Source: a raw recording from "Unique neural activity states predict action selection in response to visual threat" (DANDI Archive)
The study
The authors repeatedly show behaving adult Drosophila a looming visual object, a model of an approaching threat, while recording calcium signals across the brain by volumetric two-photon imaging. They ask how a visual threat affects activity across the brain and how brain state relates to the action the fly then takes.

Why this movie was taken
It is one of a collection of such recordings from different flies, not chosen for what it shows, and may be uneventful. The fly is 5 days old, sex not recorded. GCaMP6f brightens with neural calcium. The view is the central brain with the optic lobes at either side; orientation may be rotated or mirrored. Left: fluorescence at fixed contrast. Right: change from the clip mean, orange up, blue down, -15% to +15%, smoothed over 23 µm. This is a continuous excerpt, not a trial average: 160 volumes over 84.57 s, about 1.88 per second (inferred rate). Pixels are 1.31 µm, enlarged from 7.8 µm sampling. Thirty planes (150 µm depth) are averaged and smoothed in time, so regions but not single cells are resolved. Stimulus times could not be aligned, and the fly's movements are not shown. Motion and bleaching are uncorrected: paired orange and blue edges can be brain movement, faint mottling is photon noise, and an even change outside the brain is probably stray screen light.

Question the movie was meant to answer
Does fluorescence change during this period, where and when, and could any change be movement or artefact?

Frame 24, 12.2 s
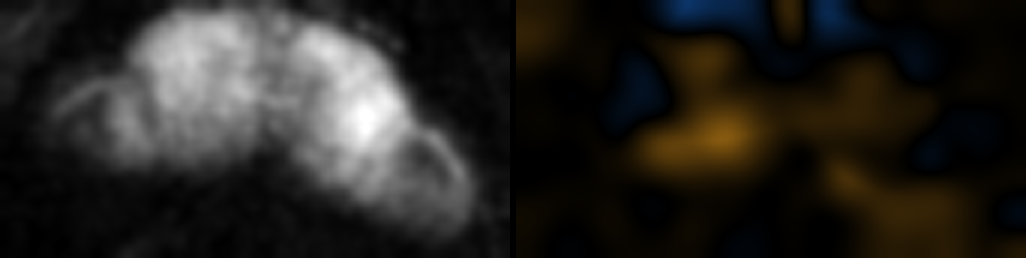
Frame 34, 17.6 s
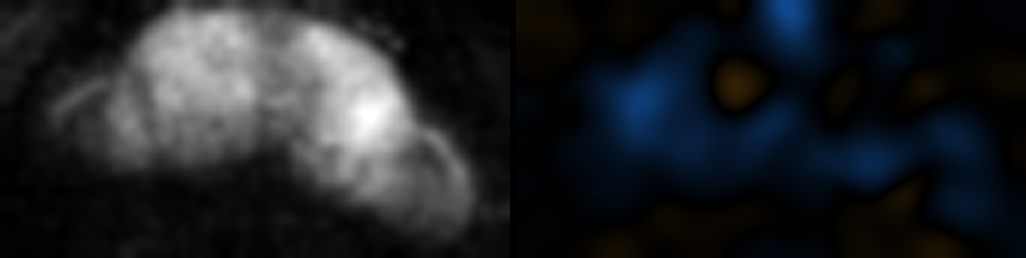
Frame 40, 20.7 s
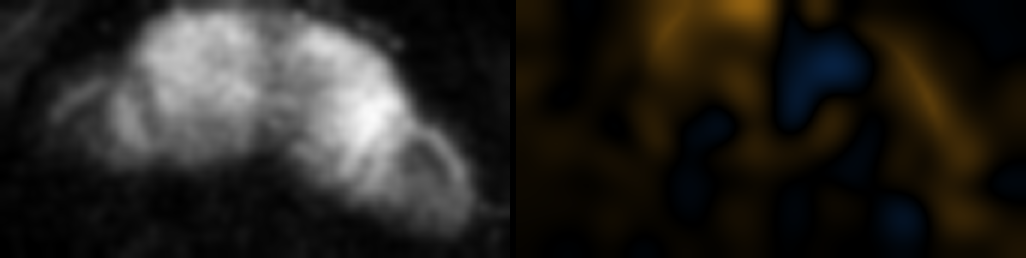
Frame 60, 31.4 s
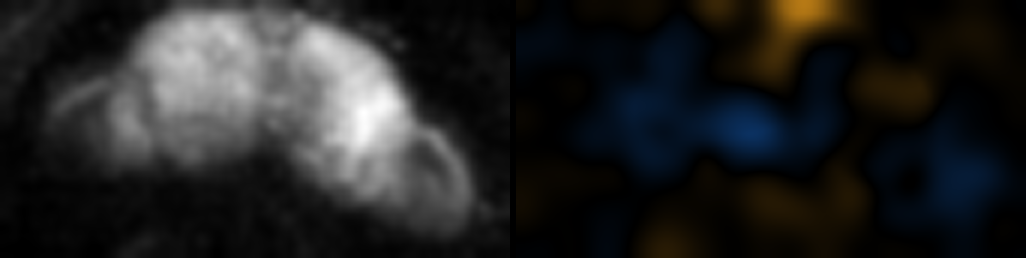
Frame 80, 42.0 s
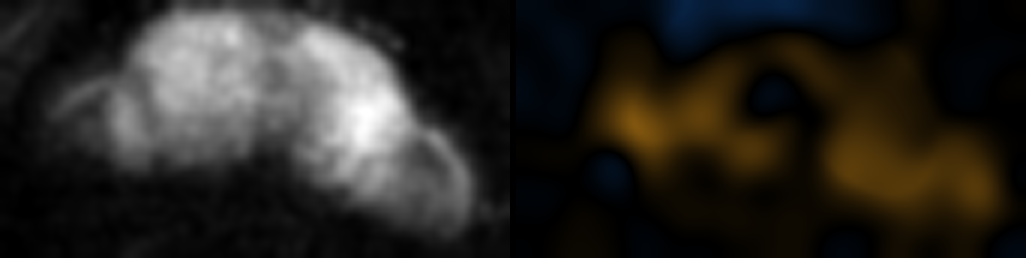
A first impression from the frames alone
Notch flashes may begin a stereotyped movement sequence: flash, then the brain slides away from its convex margin. After six of the seven flashes the brain moves about 1 to 2 µm away from its convex margin within roughly 1 to 3 s (near 12.2, 35.1, 45.7, 53.2, 70.7 and 83 s), giving low convex rims and, at most of these times, a raised concave side. The flash at 23.4 s is the exception, with the brain lying toward the margin. The earlier notes used the slides to reject sideways motion as the cause of each flash, but did not ask whether the flash predicts the slide. A repeated motor act with an early local phase and a later whole-brain displacement would fit. It would make the notch either the command or first mechanical sign of that act. Caution: slides away also precede the flashes at 43.6 and 68.1 s, so the order may be part of a back-and-forth oscillation.

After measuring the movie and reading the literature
Midline brain flashes often precede brain wobble
In one fly, a small spot at the midline edge of the brain flashed seven times and the brain shifted about one to two micrometres within three seconds of six of them, but similar shifts also occurred before or without flashes and a second fly showed the opposite order, so the flash is not shown to start a movement.

Three needed tests come first because they failed or could not be run. The second fly gives the opposite order. The full recording and the behaviour video are not available, so neither an average over many events nor the fly's act can be tested. Thirty planes are averaged, so axial motion cannot be excluded.

The timing described is nonetheless present in this clip. Seven flashes of 25-32% occur 8-17 s apart, form a compact midline wedge, and remain at 20-33% after in-plane motion is removed. A displacement fit that ignored the notch and recovered artificial shifts shows that six of seven flash peaks are followed within about 3 s by movement of at least 0.7 µm away from the convex side; 23.4 s is the exception. At the reader's six times the convex rim is low in six and the concave rim raised in five. A 2-3 s lag beats shuffled events (lag-corrected p = 0.022) and phase-randomised signals (p = 0.012-0.018), and appears in both halves. The effect is fragile: with motion-corrected peaks it is five of seven, p = 0.064, and from flash onset the swing does not differ from chance (p = 0.29).

Initiation is not supported. Slides come just before three of seven flashes, five of eleven large slides are tied to none of the seven, and a control matched for position and velocity is not significant (p = 0.11). Displacement predicts notch brightness about as well as the reverse. The slide is a deformation: optic lobes move about a third as far. In fly-228, none of eight notch peaks is followed by an away-slide and six of eight are followed by movement toward the margin.

Could processing have made it? Smoothing in time blurs onsets by about half a second and inflates correlations; smoothed independent noise reaches this correlation in 0.8% of runs, so smoothing alone is unlikely. Averaging depth could turn axial movement into a flash, the frame edge could let tissue enter, and an 85 s excerpt with seven events could show a chance order.

I favour a shared behavioural cause, inferred rather than seen; a mechanical flash remains open. The nearest paper opened, PMC10495430, shows local pars intercerebralis activity related to running; that the notch is this region is a guess from position. Moving autofluorescent tissue is documented in larvae (PMC12214772). The source abstract reports neither feature. What is left as new is an order of events in one fly, unrepeated.

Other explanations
1. Mechanical flash: axial movement, or gut or other autofluorescent tissue entering from above the frame edge (about 30%). For: the wedge touches the top of the field, 30 planes are averaged so depth movement cannot be measured, displacement also predicts notch brightness, and in fly-228 notch brightness follows displacement. Against: flashes occur at differing positions, exceed the 2.8% per µm notch gradient, survive in-plane correction and have no dim partner.

2. Coincidence of two quasi-rhythmic signals (about 15%). For: seven events, p values rising to 0.06 with small changes of event definition, matched control p = 0.11, opposite sign in fly-228. Against: same lag in both halves, phase-randomised p = 0.012-0.018.

3. The notch commands or begins a motor act, as proposed (about 5%). For: preferred lag; notch is the best leading pixel. Against: slides before flashes, slides without large flashes, failure at 23.4 s, opposite order in fly-228.

4. Looms drive both: unlikely. Flashes show no clear 7.5-7.6 s phase (R = 0.20-0.28; weak test with seven events and unknown stimulus times), and loom-averaged displacement is only 0.17-0.40 µm in four other flies.

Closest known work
NEAREST: PMC10495430 (opened), dorsal-brain cell imaging in behaving flies. Same: a compact midline pars intercerebralis cluster with its own dynamics; neurons anticorrelated with running concentrated there. Differs: cells resolved, red channel for motion, behaviour filmed, and brain movement before registration not correlated with running (r = 0.02). What is left as new: only the flash-then-displacement order, 6 of 7 events in one fly, unrepeated.

PMC6395010 (opened): components in the pars intercerebralis, and brain-edge movement artefacts with large transients that also occur in GFP controls; no timing between them in the passages read.

PMC10168698 (opened): lists pars intercerebralis components; movement corrected, not analysed, in the passages read.

PMC12214772 (opened): larval imaging where a structure presumed to be the oesophagus shifts and gives time-varying autofluorescence; supports rival 1, different stage and region.

PMC7316511 and PMC5315463 (not opened): proboscis motor control; relevant only if the act is proboscis movement.

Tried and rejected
Sideways motion as cause of the flash: dx SD 0.25 µm; no significant lagged relation (p = 0.25-0.30). In-plane vertical motion as cause: notch gradient about 2.8% per µm, too small. Global brightness change: event average p = 0.78-0.87. Loom locking: no clear phase. A bilateral pair of spots: r = 0.42, the right spot nearly absent in the first two events, so not claimed. Display smoothing as the sole source of the lag: independent noise smoothed as in the file reaches r = 0.44 in 0.8% of runs. Onset-based swing: p = 0.29.

